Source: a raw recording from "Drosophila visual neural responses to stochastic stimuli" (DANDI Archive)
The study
The authors change ion channel expression in single cell types of the fly motion-detection circuit and ask how the timing of excitatory and inhibitory inputs sets the speed tuning of the direction-selective neurons T4 (light edges) and T5 (dark edges).

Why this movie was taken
It is one of many recordings of T4/T5 visual responses in manipulated and control flies. By its label this female is a genetic control: slo (potassium channel) overexpression transgene, no target cell type. Two-photon imaging (930 nm) of the optic lobe in a living fly; T4 and T5 express GCaMP6f, brighter when calcium rises. Left: fluorescence, fixed contrast. Right: dF/F against each pixel's 25th percentile, -100% black to +729% white, so no change is dark grey. The clip is 0-59.69 s, the first 780 of 12762 raw frames, 4 averaged per frame (about 0.31 s), at the stated 13 Hz (a header says 3 Hz, taken to be an error). The session included isolated bars; the stimulus during this clip is not stored. 474 raw frames were shifted back by over 8 px, leaving black margins and jumps; edge changes may be artefacts. Stripes or uniform flicker are probably stray stimulus light. Scale and orientation unknown; bleaching uncorrected.

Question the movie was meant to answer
Does calcium in T4/T5 change during visual stimulation in this control, and if so where and when?

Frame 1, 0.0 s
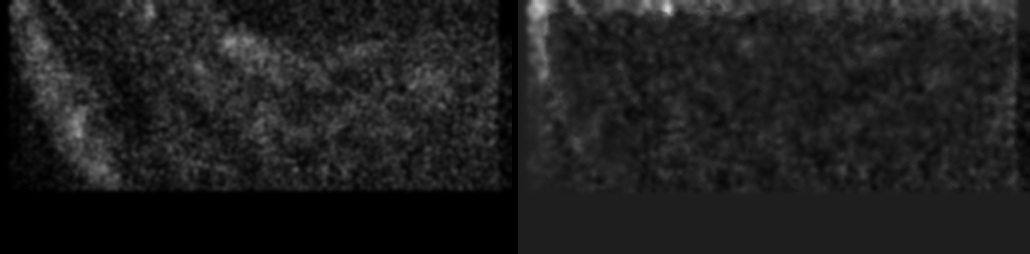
T4 and T5 neurons, filmed here in a living fly, are the first strongly direction-selective cells in its motion pathway. From other work, T4 dendrites in the medulla compare light-edge signals from neighbouring points in visual space, T5 dendrites in the lobula do the same for dark edges, and both send axons to four lobula plate layers, one per preferred direction. Motion in the preferred direction brings excitation and inhibition together in an order that depolarises the cell, opening voltage-gated calcium channels; GCaMP6f then brightens, and decays over some hundreds of milliseconds. Slo, a calcium-activated potassium channel, could alter input timing if overexpressed, but this control has no targeted cell type, so its T4/T5 should show near-normal responses.

At the start the neurons appear to be near resting calcium. GCaMP6f outlines a curved, dense band and a broader, fainter, patchy neuropil, probably separate layers of T4/T5 processes, though I cannot assign them to medulla, lobula or lobula plate. The dF/F is almost uniformly close to zero through the neuropil, and the close-up shows only noise-sized mottling. The high values confined to the borders probably come from the frame shift rather than from active neurons.

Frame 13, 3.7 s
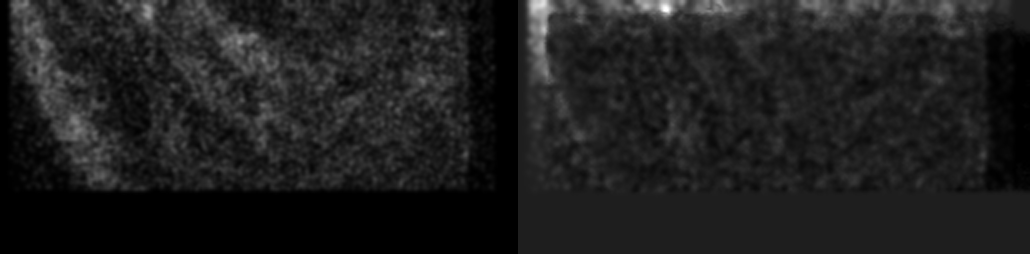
The T4/T5 neurons stay near baseline through these first 3.7 s, with no calcium rise that stands out from noise. Both the dense band and the patchy neuropil keep dF/F close to zero, and the small bright specks change position from one moment to the next. A response would more likely appear as a patch of neighbouring processes in one layer, rising quickly and then decaying over several hundred milliseconds.

This quiet fits cells receiving no strong preferred-direction motion: T4/T5 usually respond weakly to static scenes, and inhibition suppresses them during opposite motion. Without the stimulus record, I cannot separate that from a blank screen, or from a stimulus outside these cells' receptive fields.

The faint oblique lines in dF/F follow the layer borders, so they probably reflect tissue displacement, perhaps from the living fly moving its brain, with imperfect realignment. The jump near 1.2 s and the dark side margin are frame shifts, not inhibition.

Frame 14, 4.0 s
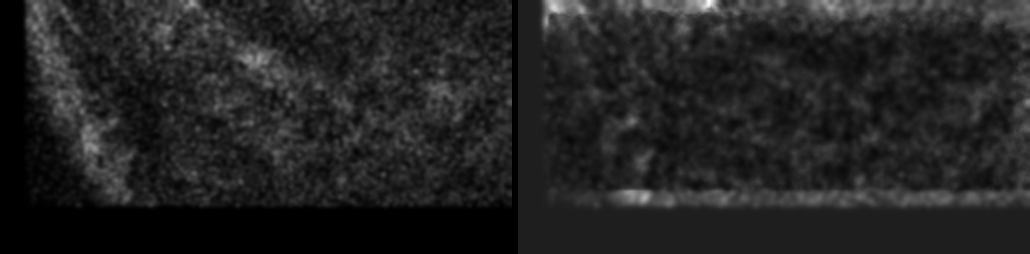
The T4/T5 neurons show no convincing calcium rise between 3.7 and 4.0 s. The dense band and the patchy neuropil both keep their earlier GCaMP6f brightness, and dF/F across the interior stays near zero with noise-sized mottling. Both layers are displaced together by a frame shift, so the bright strips along the borders are tissue placed over pixels whose baseline was mostly empty margin, not newly active processes.

Two faint dF/F spots lie beside the lower part of the dense band. A small local calcium signal there is possible, but they follow the band's displaced inner edge and appear with the shift, so misregistration is the likelier cause. A real response should stay with the same processes after realignment and fade over several hundred milliseconds.

The cells are therefore probably still without effective preferred-direction drive, though a weak response could be hidden by the noise and the shift.

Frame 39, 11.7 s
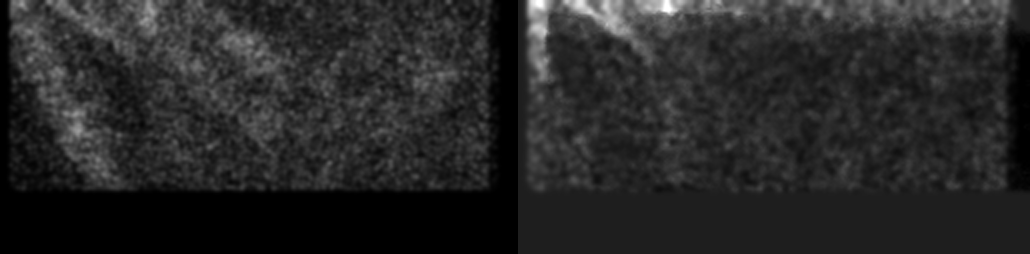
A compact group of T4/T5 processes raises its calcium and then lets it fall, just as light from the stimulus screen probably starts to increase. The group lies in the broad neuropil, on the side away from the dense band. Its GCaMP6f is at rest at 8.0 s, climbs from about 8.6 s to roughly 60% above rest at 9.8 s, and is nearly back to the level of its surroundings by 11.7 s. The rest of the layer rises only slightly and steadily, and so does the tissue-free corner outside the dense band, so that part is probably stray screen light rather than calcium.

A light edge entering the receptive fields of a few neighbouring columns would explain both, because each cell samples a small part of visual space. Four other control flies of this dataset also respond at 9–10.5 s of their clips, which favours a shared stimulus over brain movement.

By 11.7 s a second, oblique strand lights up between the dense band and the patchy neuropil, with a larger dF/F increase. The alignment is almost unchanged from 10.5 s, so a frame shift alone does not explain it. It may be a neurite becoming active, although movement in depth could also bring it into focus.

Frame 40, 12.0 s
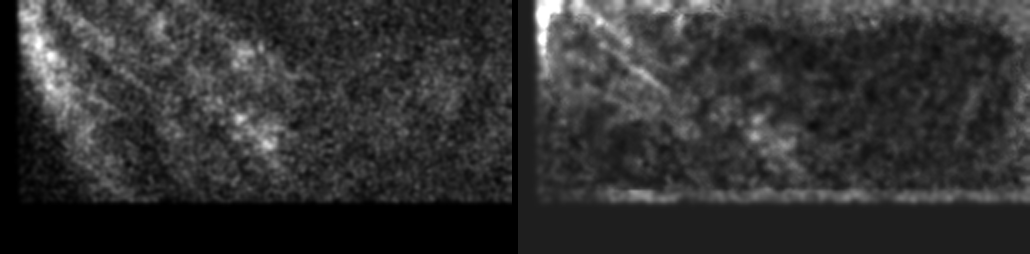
T4/T5 processes begin to respond in three places almost together: a compact patch of the broad neuropil, the upper part of the dense band, and the thin strand between them. Within about 0.3 s the patch and the upper band each exceed twice their resting GCaMP6f brightness, which is fast enough for GCaMP6f. A few neighbouring columns driven together would look this confined.

The brain has probably moved as well, because the alignment jumps, and this exaggerates the band's dF/F along the margin. When the displaced layers are compared in register, however, both rises remain, while the lower band and the rest of the neuropil hardly change. Such local gains favour calcium over a general refocusing of the layers, though depth movement could contribute.

The strand from 11.7 s is now longer and about twice as strong, as expected if an active neurite joins the two layers. From other work, T4 dendrites lie in the innermost medulla layer and T4/T5 axons end in the lobula plate (PMC5582866). The band could therefore be T4 dendrites and the broad neuropil the lobula plate, but this is still a guess.

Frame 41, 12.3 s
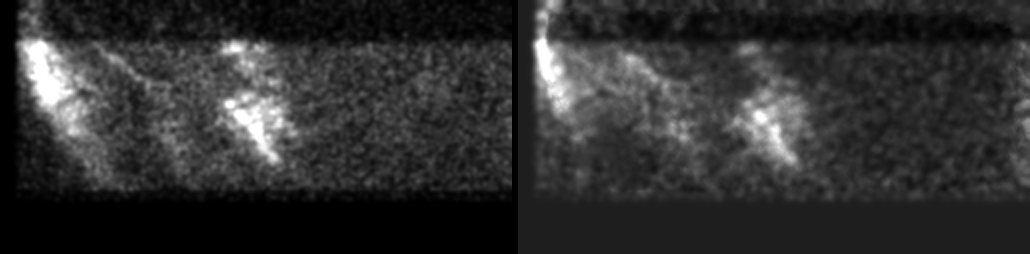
T4/T5 processes in the compact neuropil patch now show the strongest calcium response so far. The spots that began brightening at 12.0 s have merged into an oblique cluster about four times brighter than at rest, with a much larger dF/F increase in nearly the same place, while the neuropil farther from the dense band stays near baseline. A rise continuing over two successive averages fits calcium entering a few neighbouring, depolarised columns, with GCaMP6f still accumulating signal.

The upper dense band also brightens further, to about three times its resting level, and its rise starts to spread into the lower band. The thin line between the layers strengthens with them, which fits an active neurite better than a fixed boundary. Dendrites, connecting neurites and terminals of the same cells would be expected to rise together like this, although I cannot trace a single cell from end to end.

The alignment jumps again, so brain movement in depth could add to the brightening.

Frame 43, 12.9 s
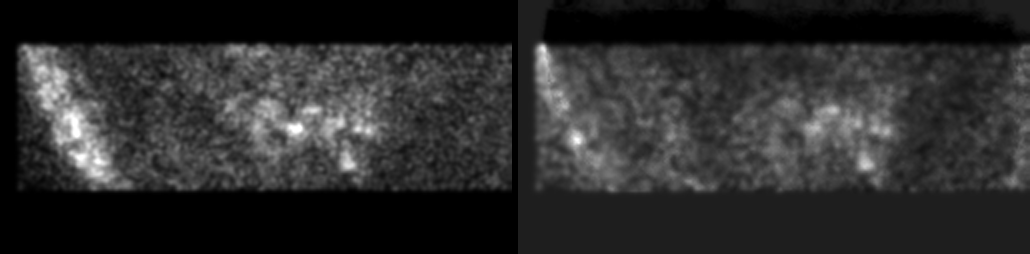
T4/T5 processes pass activity on across the broad neuropil. The cluster that peaked at 12.3 s falls to less than half of that rise by 12.9 s, while processes in the middle of the neuropil, farther from the dense band, reach their peak at 12.6 s, and a new spot lights up near the neuropil's lower edge. dF/F follows the same sequence. Because columns are laid out retinotopically, an edge or bar crossing the visual field could recruit neighbouring columns in turn; a progressing signal of this kind is more informative than one bright patch. The fading fits calcium clearance and GCaMP6f decay.

Activity moves along the dense band over the same 0.6 s: its upper part falls to about a third of its rise, while its lower part triples in brightness. Both layers are therefore probably following the same drive, each through its own retinotopic map.

Brain movement could mimic a sweep, especially across the jump at 12.3–12.6 s. Alignment then holds nearly steady, however, and one central spot stays put while its neighbours change, which favours calcium over sideways displacement. Tilt or depth movement remains possible, and direction cannot be tied to an unrecorded stimulus.

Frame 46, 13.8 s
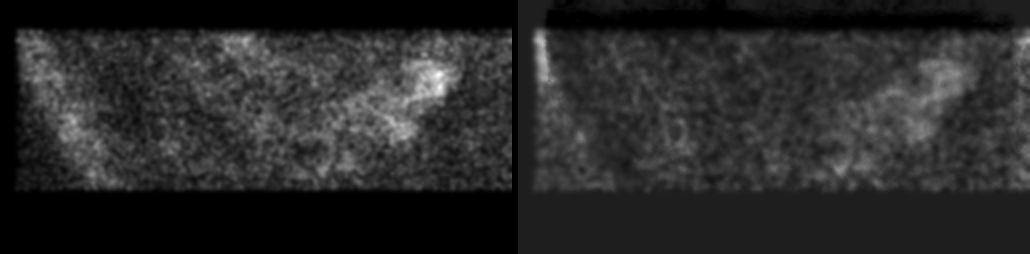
T4/T5 processes continue to pass activity along the broad neuropil, away from the dense band. The central spot fades by 13.2 s while a pair farther along and the spot near the lower edge brighten; by 13.5 s the peak has moved outward, and at 13.8 s it occupies a broader patch at the far end. dF/F follows at each step. The lower-edge spot peaks at 13.2 s, fades and largely disappears almost in place, supporting local calcium transients over tissue sliding sideways. A moving edge or bar crossing successive columns is a likely cause, with calcium clearance and GCaMP6f decay leaving only a short trail.

The dense band's activity, which had moved to its lower part, now fades near the lower border of the field while the neuropil sweep goes on. The band's wave may simply have run out of the imaged area, so its early end does not argue against a shared drive. The other possibility is that the band's processes here sample positions the stimulus has already passed. Alignment drifts only slightly over these frames, so sideways movement explains little of the sweep.

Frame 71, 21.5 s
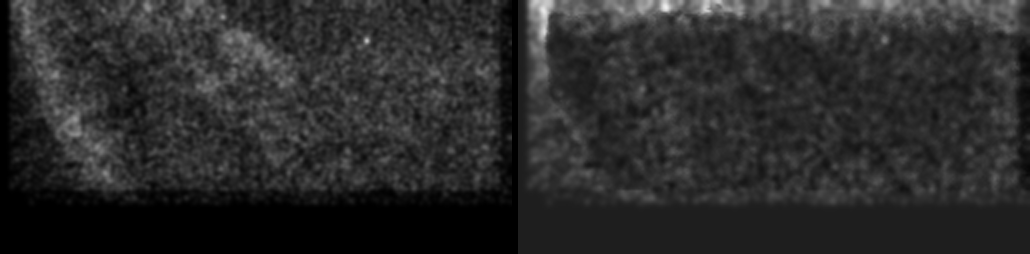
T4/T5 processes at the far end of the neuropil reach their peak at about 14.2 s and return close to resting calcium by 15.1 s; the tissue then stays quiet through 21.5 s. Only a faint GCaMP6f remnant is left at 15.1 s, while dF/F there is already close to baseline. Loss within about 1 s fits calcium being pumped out and GCaMP6f decaying once the columns are no longer driven.

At 19.1 s the alignment nearly matches that at 13.8 s, yet the patch is absent. It was therefore not a fixed bright structure shifted into place, which strengthens the case for a calcium transient, though a brief movement in depth remains possible.

No second sweep appears. Fluorescence stays slightly raised everywhere, by much the same amount in tissue-free parts, so this is probably light from a screen that has become brighter and is now steady, not sustained calcium. T4/T5 respond to moving edges rather than constant light, so a pause with a bright, static screen would leave them quiet. The border brightening again follows frame shifts.

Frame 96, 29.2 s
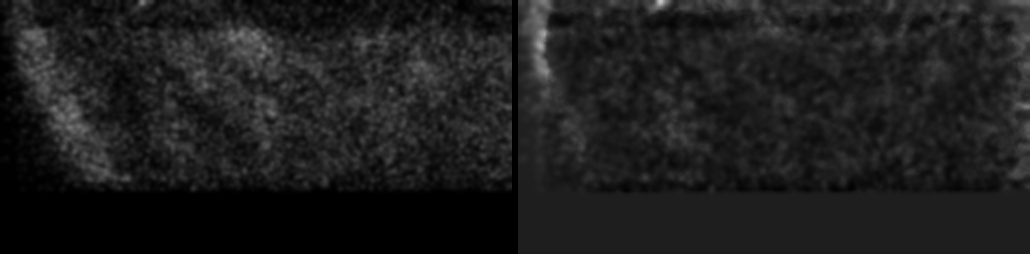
T4/T5 processes pass activity outward across the broad neuropil a second time, then return to rest. A small group beside the inner strand brightens weakly at 22.8 s. At 24.0–24.3 s an oblique strip facing the dense band and the inner strand light up; at 24.6 s a strong cluster flares next to them, by 25.2 s a branching group fills the middle, and the peak then runs through the outer neuropil at 25.8 s to the far end at 26.2 s. dF/F is near baseline by about 27 s and stays there through 29.2 s.

The activity advances frame by frame from near the dense band to the far end, along much the same strip as the 12–14 s sweep. A moving edge crossing retinotopic columns in the same direction would explain both, although brain movement in depth could modulate individual patches.

This time the dense band and the thin line stay silent, and the stray screen light falls, from about 22 to 26 s. A dark edge is therefore a likely stimulus, and T5 the likely responders. The band and line joined only when the screen brightened, as expected of T4 dendrites in the medulla and a T4 axon leaving them, since T4 cells respond to light edges (PMC5582866). That identification remains an inference.

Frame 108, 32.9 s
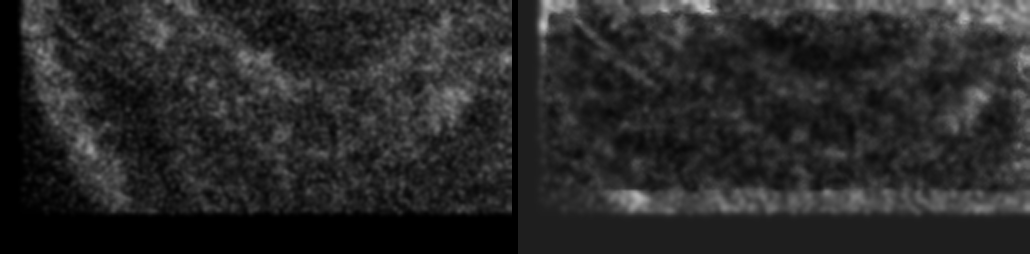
T4/T5 processes stay near resting calcium until the last moment, when the far end of the neuropil begins to respond. dF/F is nearly flat through 30.5 s. From 31.1 to 32.3 s a faint patch seems to appear at the far end, but a dim patch of resting GCaMP6f already lay there at 29.2 s. The alignment jumps before 31.1 s and places it over pixels with a lower baseline; compared in register, the far end does not brighten before 32.9 s.

At 32.9 s it does: within about 0.3 s an oblique cluster there becomes roughly 50% brighter, while the rest of the neuropil and the dense band remain at rest. A few neighbouring columns beginning to be driven would produce this, as GCaMP6f builds up. The fine lines that appear in dF/F beside the dense band come with another frame shift and are not brighter in register, so they are probably mismatches.

No activity travels outward from the dense band first, unlike the earlier sweeps. Further rise or decay in the same processes would favour calcium over depth movement.

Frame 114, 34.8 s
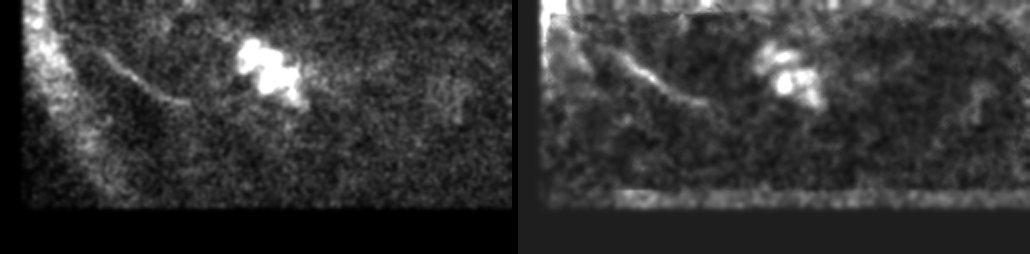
T4/T5 processes in the broad neuropil respond strongly, and activity travels toward the dense band, opposite to the two earlier sweeps. The far-end patch from 32.9 s becomes two bright, branching groups at 33.2 s that fade by about 34.2 s. This rise and decay strengthens the case for calcium there. Processes in the middle brighten at 34.5 s, and a cluster nearer the dense band flares by 34.8 s, as bright as the inner clusters of the earlier sweeps.

The dense band reverses too: its lower part brightens modestly at 33.5–34.2 s and its upper part strongly at 34.8 s, together with the thin line, whereas the 12–14 s activity ran from upper to lower. Matching reversals in both layers, while the stray screen light rises again, fit a light edge crossing the same columns the other way. Band and line joining again would fit T4 dendrites and a T4 axon.

Except at the far end, this sweep runs in a strip beside the one used by the outward sweeps, with little overlap. From other work, opposite directions of motion drive T4/T5 terminals in adjacent lobula plate layers (PMC5582866), so two such layers are a likely explanation. Alignment barely shifts from 34.5 to 34.8 s, so sideways movement is a poor explanation for the flare.

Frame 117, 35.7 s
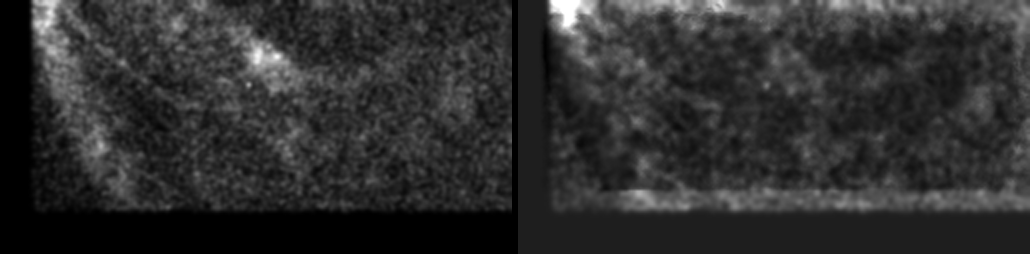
T4/T5 processes that flared nearest the dense band now return toward resting calcium, ending the inward sweep. The cluster shrinks within nearly the same outline over about 0.9 s, from a saturated patch to a dim oblique strip. This gradual fading fits calcium clearance and GCaMP6f decay better than tissue leaving focus all at once. By 35.7 s about a quarter of its rise remains, so the strip combines resting GCaMP6f with calcium that is still being cleared.

The thin line strengthens to its peak at 35.1 s and the upper dense band stays bright, when the cluster is already beginning to fall; then both dim. In the 12–14 s sweep they brightened early; here they peak late, as expected if the same stimulus path were crossed in reverse. This supports an active neurite for the line, and the upper band as part of the sweep. The alignment jumps at 35.1 and 35.4 s, however, so the band's marginal dF/F is partly artefact, and depth movement could still contribute.

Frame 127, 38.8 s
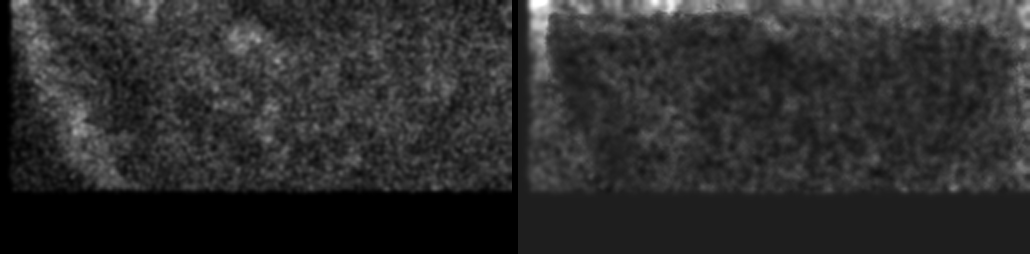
T4/T5 processes finish returning to rest and stay there, with no new calcium rise through 38.8 s. The inner strip that flared in the last sweep keeps a weak GCaMP6f signal, but its dF/F is nearly flat from 36.3 s onward. This supports the earlier reading that the remnant is mostly resting indicator. The upper dense band also settles to its usual brightness, and the thin line beside it is no longer distinct. Losing the line as activity ends is compatible with an active neurite, but a small movement in depth could hide it too.

The quiet of about 3 s resembles the pauses after the earlier sweeps. A gap between stimuli is a likely cause, though motion these cells do not prefer could leave them equally quiet. The bright strips growing along the upper and side borders follow the frame shifts while the interior stays flat, so they are not responses.

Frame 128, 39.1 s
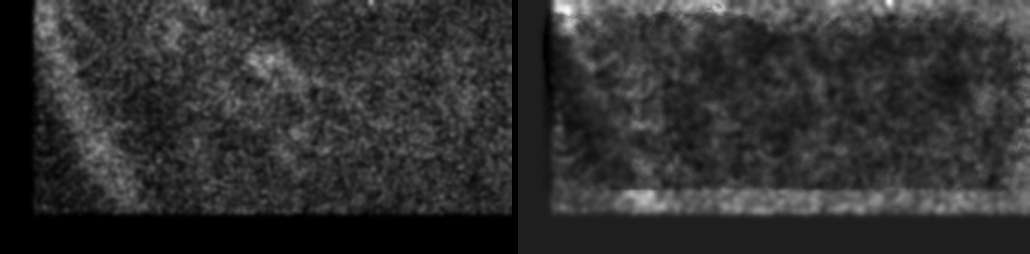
T4/T5 processes stay near resting calcium between 38.8 and 39.1 s, so the pause after the inward sweep continues. The dense band and the inner oblique strip are displaced together by about the same distance and keep much the same GCaMP6f brightness. The strip looks slightly longer, but dF/F there stays near baseline, so I would not call this a new response.

The faint dF/F streaks beside the dense band, and the darker zone next to them, appear with that displacement. Tissue now lies over pixels whose baseline came from other structures, so these are probably mismatches rather than calcium entry or inhibition; the bright lower border has the same cause. Resting indicator in the strip moving with the tissue again supports reading it as a persistent structure. A weak response could still be hidden by the shift, and would need to grow or decay in the same processes to be convincing.

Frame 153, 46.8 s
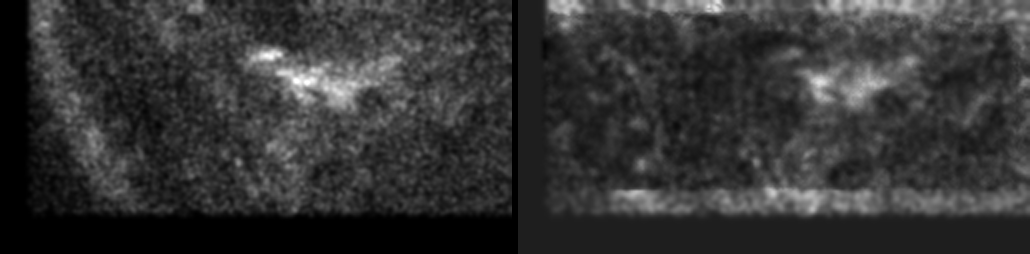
T4/T5 processes respond in another inward sweep after about 6 s near rest. Through 44.3 s the neuropil stays flat and the inner strip keeps only its resting GCaMP6f. By 45.5 s a patch at the far end brightens with a clear dF/F rise; the outer neuropil peaks at 45.8 s, and by 46.8 s the far end has faded and a strong, branching cluster runs from the middle of the neuropil to the inner strip. The peak moves inward frame by frame, along much the same strip as the 33–35 s sweep. A moving edge or bar recruiting retinotopic columns from far to near would explain this order.

The alignment at 46.8 s is close to that at 44.3 s, when the cluster was absent, so calcium entry is likelier than a shifted structure; depth movement remains possible. The cluster's inner end has a smaller dF/F rise despite its brightness, probably because resting indicator raises its baseline.

The dense band and thin line do not join, and the stray screen light falls from about 45.5 s, as in the 24–26 s sweep. A dark edge driving mainly T5 is therefore likely, with the silent band again fitting T4 dendrites. Sweeps recurring every 10–12 s with changes in screen light point to a repeated stimulus rather than spontaneous activity.

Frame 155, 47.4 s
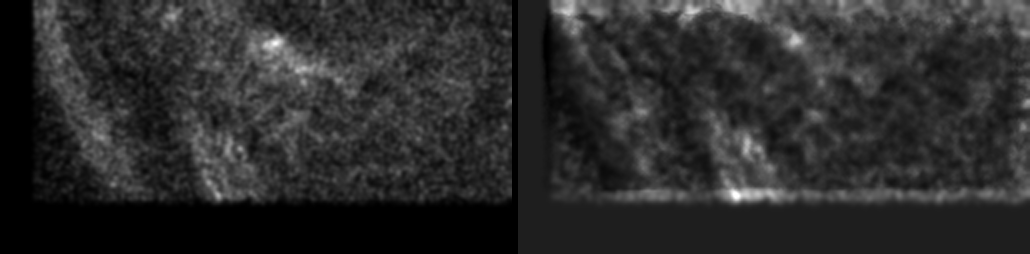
T4/T5 processes carry the inward sweep on toward the dense band, now frame by frame. The outer part of the branching cluster dims first, while its inner end flares at 47.1 s with a clear dF/F rise, then fades by 47.4 s. So resting indicator was not the whole reason for its weak dF/F at 46.8 s; calcium there was probably still rising.

As that end peaks, a separate strand lights up lower in the tissue, between the neuropil and the dense band. By 47.4 s it has widened into a grainy patch, with new activity on its dense-band side. A moving edge or bar recruiting successive retinotopic columns would explain this order, and the separate patch could be another layer or another part of the same map.

The tissue shifts only slightly, and the patch's site was already in view but dim at 46.8 s, which favours calcium entry, though depth movement could contribute. The dense band shows no clear response, and the bright dF/F at the lower border is partly artefact.

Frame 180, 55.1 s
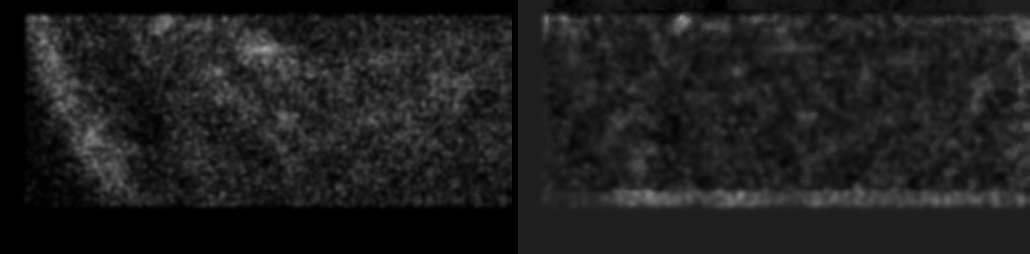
T4/T5 processes end the inward sweep and return to near resting calcium, then stay there through 55.1 s. The grainy lower patch, active at 47.4 s, is gone by 48.6 s with dF/F flat at its site. Loss within about 1.2 s fits calcium clearance and GCaMP6f decay, as after the earlier sweeps. The patch does not reappear in any of the later alignments, while the dense band and inner strip persist, so it was probably a calcium transient rather than a fixed bright structure shifted into view. A brief movement in depth remains possible.

The inner strip and a faint far-end patch keep a weak signal without a clear dF/F rise, so they probably show resting indicator. The small spots near the upper border and the lower dense band recur with the alignment and are likely mismatches.

About 7 s of quiet fits a pause in a repeated stimulus, although these moments could miss a very brief response.

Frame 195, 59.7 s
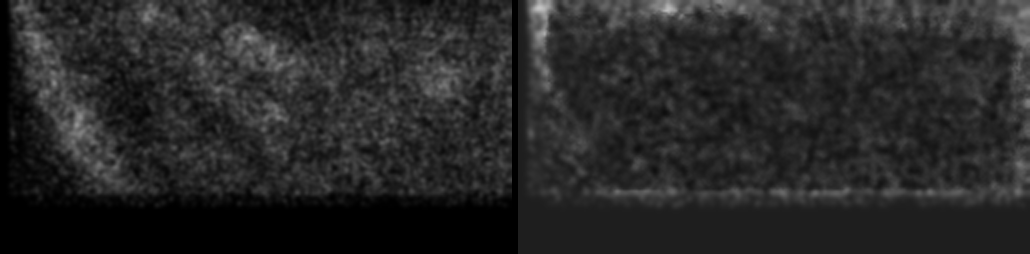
T4/T5 processes at the far end of the neuropil give one modest response before the clip ends. In register, nothing rises before about 57.2 s; the dim patch at 56.0 s is resting indicator displaced with the tissue. By 57.8–58.2 s a faint oblique chain of GCaMP6f brightens through the outer neuropil and the spot near its lower edge. The far end peaks at about 58.8 s, roughly 70% above rest, remains as a compact patch at 59.1 s, and is about halfway back by 59.7 s. A rise and fall over about 2 s in the same processes favours calcium entry, though depth movement could still contribute.

The stray screen light begins to rise at about 57.2 s, just before the response. The same pairing occurred at 8.6–10.8 s, when the far end responded as the light began to increase and before the first sweep. A light edge entering the visual field probably drives this group. The middle and inner strip do not join, so I would not call this a sweep; the clip may simply end before later columns are reached. The dense band's marginal dF/F at 59.7 s follows the shift.

Overall, T4/T5 calcium in this control does change, in brief, spatially ordered episodes timed to changes in screen light. Without the stimulus record, their direction tuning remains unknown.

